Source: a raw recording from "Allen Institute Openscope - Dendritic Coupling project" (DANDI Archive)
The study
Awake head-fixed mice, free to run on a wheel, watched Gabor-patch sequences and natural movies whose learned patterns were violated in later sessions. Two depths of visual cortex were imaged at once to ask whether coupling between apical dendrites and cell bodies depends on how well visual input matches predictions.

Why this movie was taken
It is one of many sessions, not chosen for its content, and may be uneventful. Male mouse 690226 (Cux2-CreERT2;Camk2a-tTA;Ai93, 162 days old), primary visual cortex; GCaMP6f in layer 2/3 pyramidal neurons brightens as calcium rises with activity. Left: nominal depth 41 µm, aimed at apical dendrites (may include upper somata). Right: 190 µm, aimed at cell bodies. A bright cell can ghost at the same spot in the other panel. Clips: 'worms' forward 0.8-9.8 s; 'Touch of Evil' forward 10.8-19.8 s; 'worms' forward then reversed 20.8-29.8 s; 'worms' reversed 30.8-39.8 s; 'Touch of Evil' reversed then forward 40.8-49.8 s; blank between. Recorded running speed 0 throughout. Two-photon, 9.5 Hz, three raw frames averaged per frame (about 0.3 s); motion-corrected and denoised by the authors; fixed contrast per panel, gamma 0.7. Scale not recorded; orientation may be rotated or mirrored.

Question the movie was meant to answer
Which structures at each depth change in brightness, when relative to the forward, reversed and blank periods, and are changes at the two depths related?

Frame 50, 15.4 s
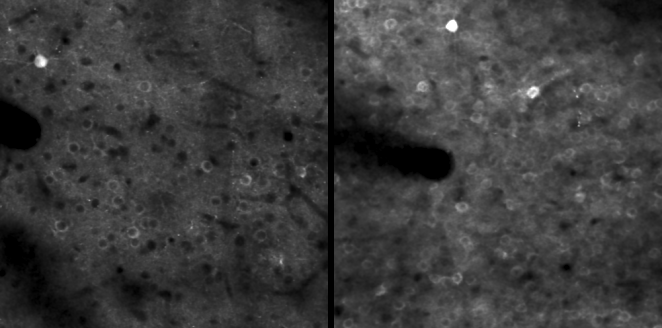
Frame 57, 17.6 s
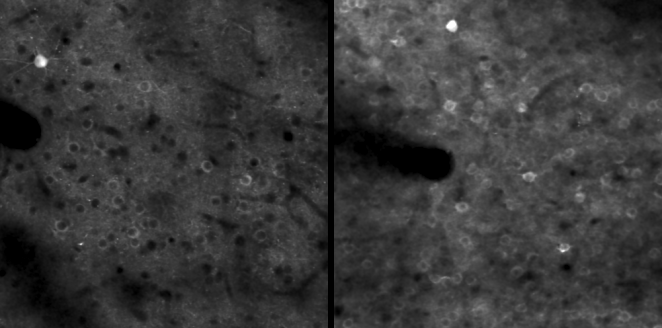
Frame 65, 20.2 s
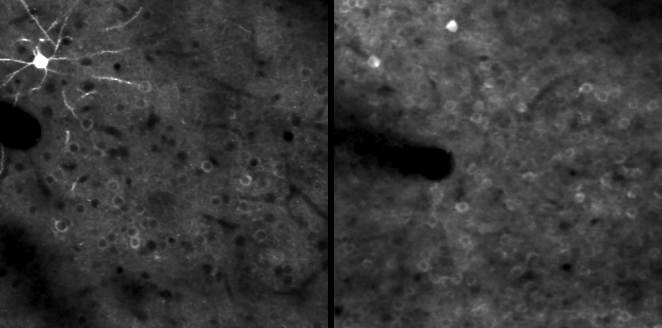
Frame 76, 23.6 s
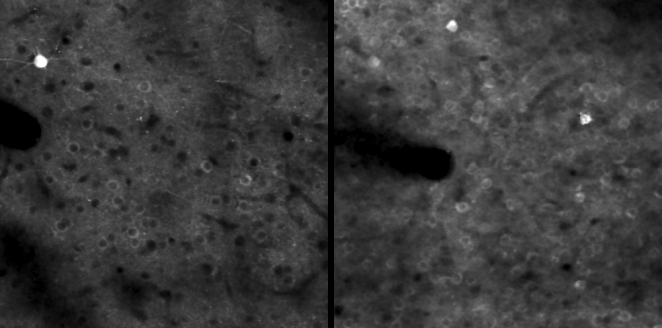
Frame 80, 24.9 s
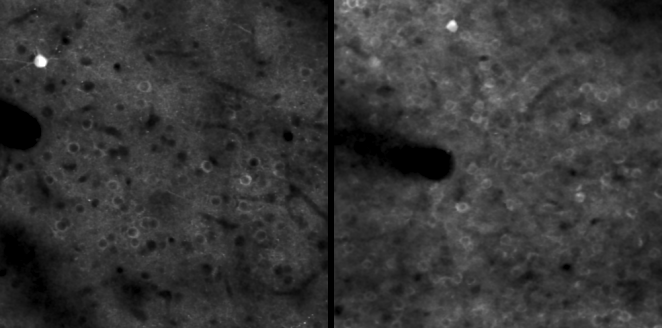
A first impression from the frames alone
A neurite stays lit for seconds before the soma beneath it fires, in both forward 'Touch of Evil' passages. Seen: the neurite is bright at 14.2 s, and the soma almost below it fires at 15.4 s as the neurite dims. In the second passage the neurite is lit at 47.0 and 48.5 s, and the soma fires at 49.5-49.8 s. Known: backpropagation would put the soma first or make the two simultaneous within one frame. Inference: this could be sustained tuft input that precedes or primes somatic output. It could also be two cells preferring successive scenes, or an axon passing overhead. The repeated order and the neurite's seconds-long activity are what deserve follow-up.

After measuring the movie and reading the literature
Neurite and deep cell likely prefer successive scenes
In mouse visual cortex a thin process near the surface glowed for about 4 seconds before a cell body beneath it fired, in both of two showings of a film opening, but so many other structures also repeat their timing with the film that the two are most likely different cells tuned to successive scenes, although no tracing was possible to prove it.

What could not be tested comes first. The process was not traced to the cell, 149 µm between the planes was not imaged, the scenes were never shuffled, and the film opening was seen only twice. Whether one cell or two are involved is therefore inferred.

What is seen: a thin process in the shallow plane lies almost directly above a cell body in the deep plane of mouse V1. In 2 of 2 forward showings of the 'Touch of Evil' opening the process glows for about four seconds, at more than ten times its noise for most of that time, and the soma then jumps from near baseline to over 40 MAD within one frame, at 15.4 and 49.5 s. Half-rise delays are 2.77 and 2.78 s. Both are otherwise silent. The process is still lit during the burst. Frame averaging and denoising limit timing to about 0.3 s, far below the delay.

The matched delay is weak evidence for a link. Half-rise times repeat with the film to within 0.65 s in 19 of 30 shallow and 17 of 35 deep spots, against 7.8 and 6.5 by shuffling, and the population replays at a lag of about 34.0 s with this pair masked out. A repeated shallow lead over 2 s occurs in 144 of 1050 pairs, 58 with the delay matched within a frame, 56 of these over 25 px apart. Four deep cells 107-254 px away fire with this soma in both passes. Structures following successive scenes would look exactly like this pair.

Evidence also speaks against one cell. The soma burst leaves no significant positive step in the ghost-free arms of the process in either pass, where 15-22% of the arms' peak would have shown. In the second passage four seconds of activity in the process leave the soma flat.

Against this reading: the position suits an apical dendrite; the soma has a small early bump in the first pass, at the process's peak; the thick segment rises slightly at that burst, though a soma ghost and a similarly timed shallow cell confound this; near pairs show a long lead slightly more often than distant ones (5 of 27 against 139 of 1023); and about half of the spots do not repeat so exactly. The owner of the process is not identified; the best-matching shallow cell (r 0.92) diverges in the second pass.

The same field in two other recordings of this mouse showed neither structure active, and the reversed half is uninformative.

No paper on this dandiset was found. Xia et al. describe sparse, precisely timed somatic episodes in mouse V1 to a clip of this film. What is left as new is one neurite doing likewise. I give two scene-locked neurons about 80% and tuft-led output in one cell about 8%.

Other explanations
1. One neuron, sustained tuft activity preceding or priming its soma, about 8%. For: position; order in 2 of 2 passages; early somatic bump in 1 of 2; small rise of the thick segment at the burst in 1 of 2. Against: no step in arms in 2 of 2 passes; bump absent in pass 2; scene-locking gives the same delay without connection. No independent event outside the film opening to test it.
2. Synaptic or network link between two cells (neurite's cell helps drive the soma), about 7%. Not testable here; the nearly 3 s delay argues against a direct link.
3. Artefact or crosstalk as the whole cause, under 3%; see observation details. Remaining few per cent: unknown.
Variants inside the two-cell answer (who owns the neurite, undecided):
- Shallow soma L(301,172), about 10%: r 0.92 over the clip, 0.89 within pass 1 but 0.63 within pass 2 and own best lag 112 frames, not 108; 130 px away, visible dendrite not joined.
- Bright deep cell R(118,25), under 5%: r 0.85 with its rim, but its unsaturated-looking left-panel signal peaks at 12.6 and 47.0 s and decays through the neurite's later peaks.
- An axon passing overhead, about 10%: thin and long-lit, but the thick middle and tapering arms look dendritic.
- A layer 2/3 cell with its soma unimaged: the rest.

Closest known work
Nearest: PMC8397750 (opened; Xia et al. 2021): mouse V1 excitatory neurons answer repeats of a 'Touch of Evil' clip with sparse episodes precisely timed to the film. Same: film title, area, repeated timed episodes. Differs: somata only, 30 s clip. Left as new here: only that a shallow neurite shows such an episode too, in one example; no new principle.
PMC6974354 (opened; Francioni et al. 2019): layer 5 V1 tuft transients mostly coincide with the soma. Same: awake V1, dendrite against soma. Differs: layer 5, traced cells, gratings.
PMC10860604 (opened): dendrites and somata of the same project line differ in violation responses, not in the same neurons; cites Smith et al. 2013 on local layer 2/3 apical events (not opened).
PMC10192216 (opened): same mouse line; dendritic segments may be independently active pieces.
PMC10619982 (search result only, a check, not opened): movie-fields in mouse visual areas and hippocampus.

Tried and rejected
- A second, longer process from (197,106) to (246,72) as the soma's true dendrite: lights at 15.8-16.4 s in pass 1 but stays at 1-2 MAD in pass 2 and fires at 44.8 s without the soma; r 0.41, inside the range of 525 shifted controls (99th percentile 0.48). Rejected.
- My first wording that the whole field replays exactly: too strong. Trace cross-correlation put only about half of the r>0.7 spots within one frame of 108 (12 of 26 left, 12 of 24 right) and only 41% of pairs kept their peak delay within 0.65 s. Replaced by half-rise counts with a shuffle test.
- Dip of the neurite-shaped mask in the right panel at the burst: soma in the background ring.
- Reversed half: its match to the forward film was weak (at most 0.10), so silence there cannot be read as direction selectivity.
- Scene-locking in another mouse: inconclusive, some correlations negative.

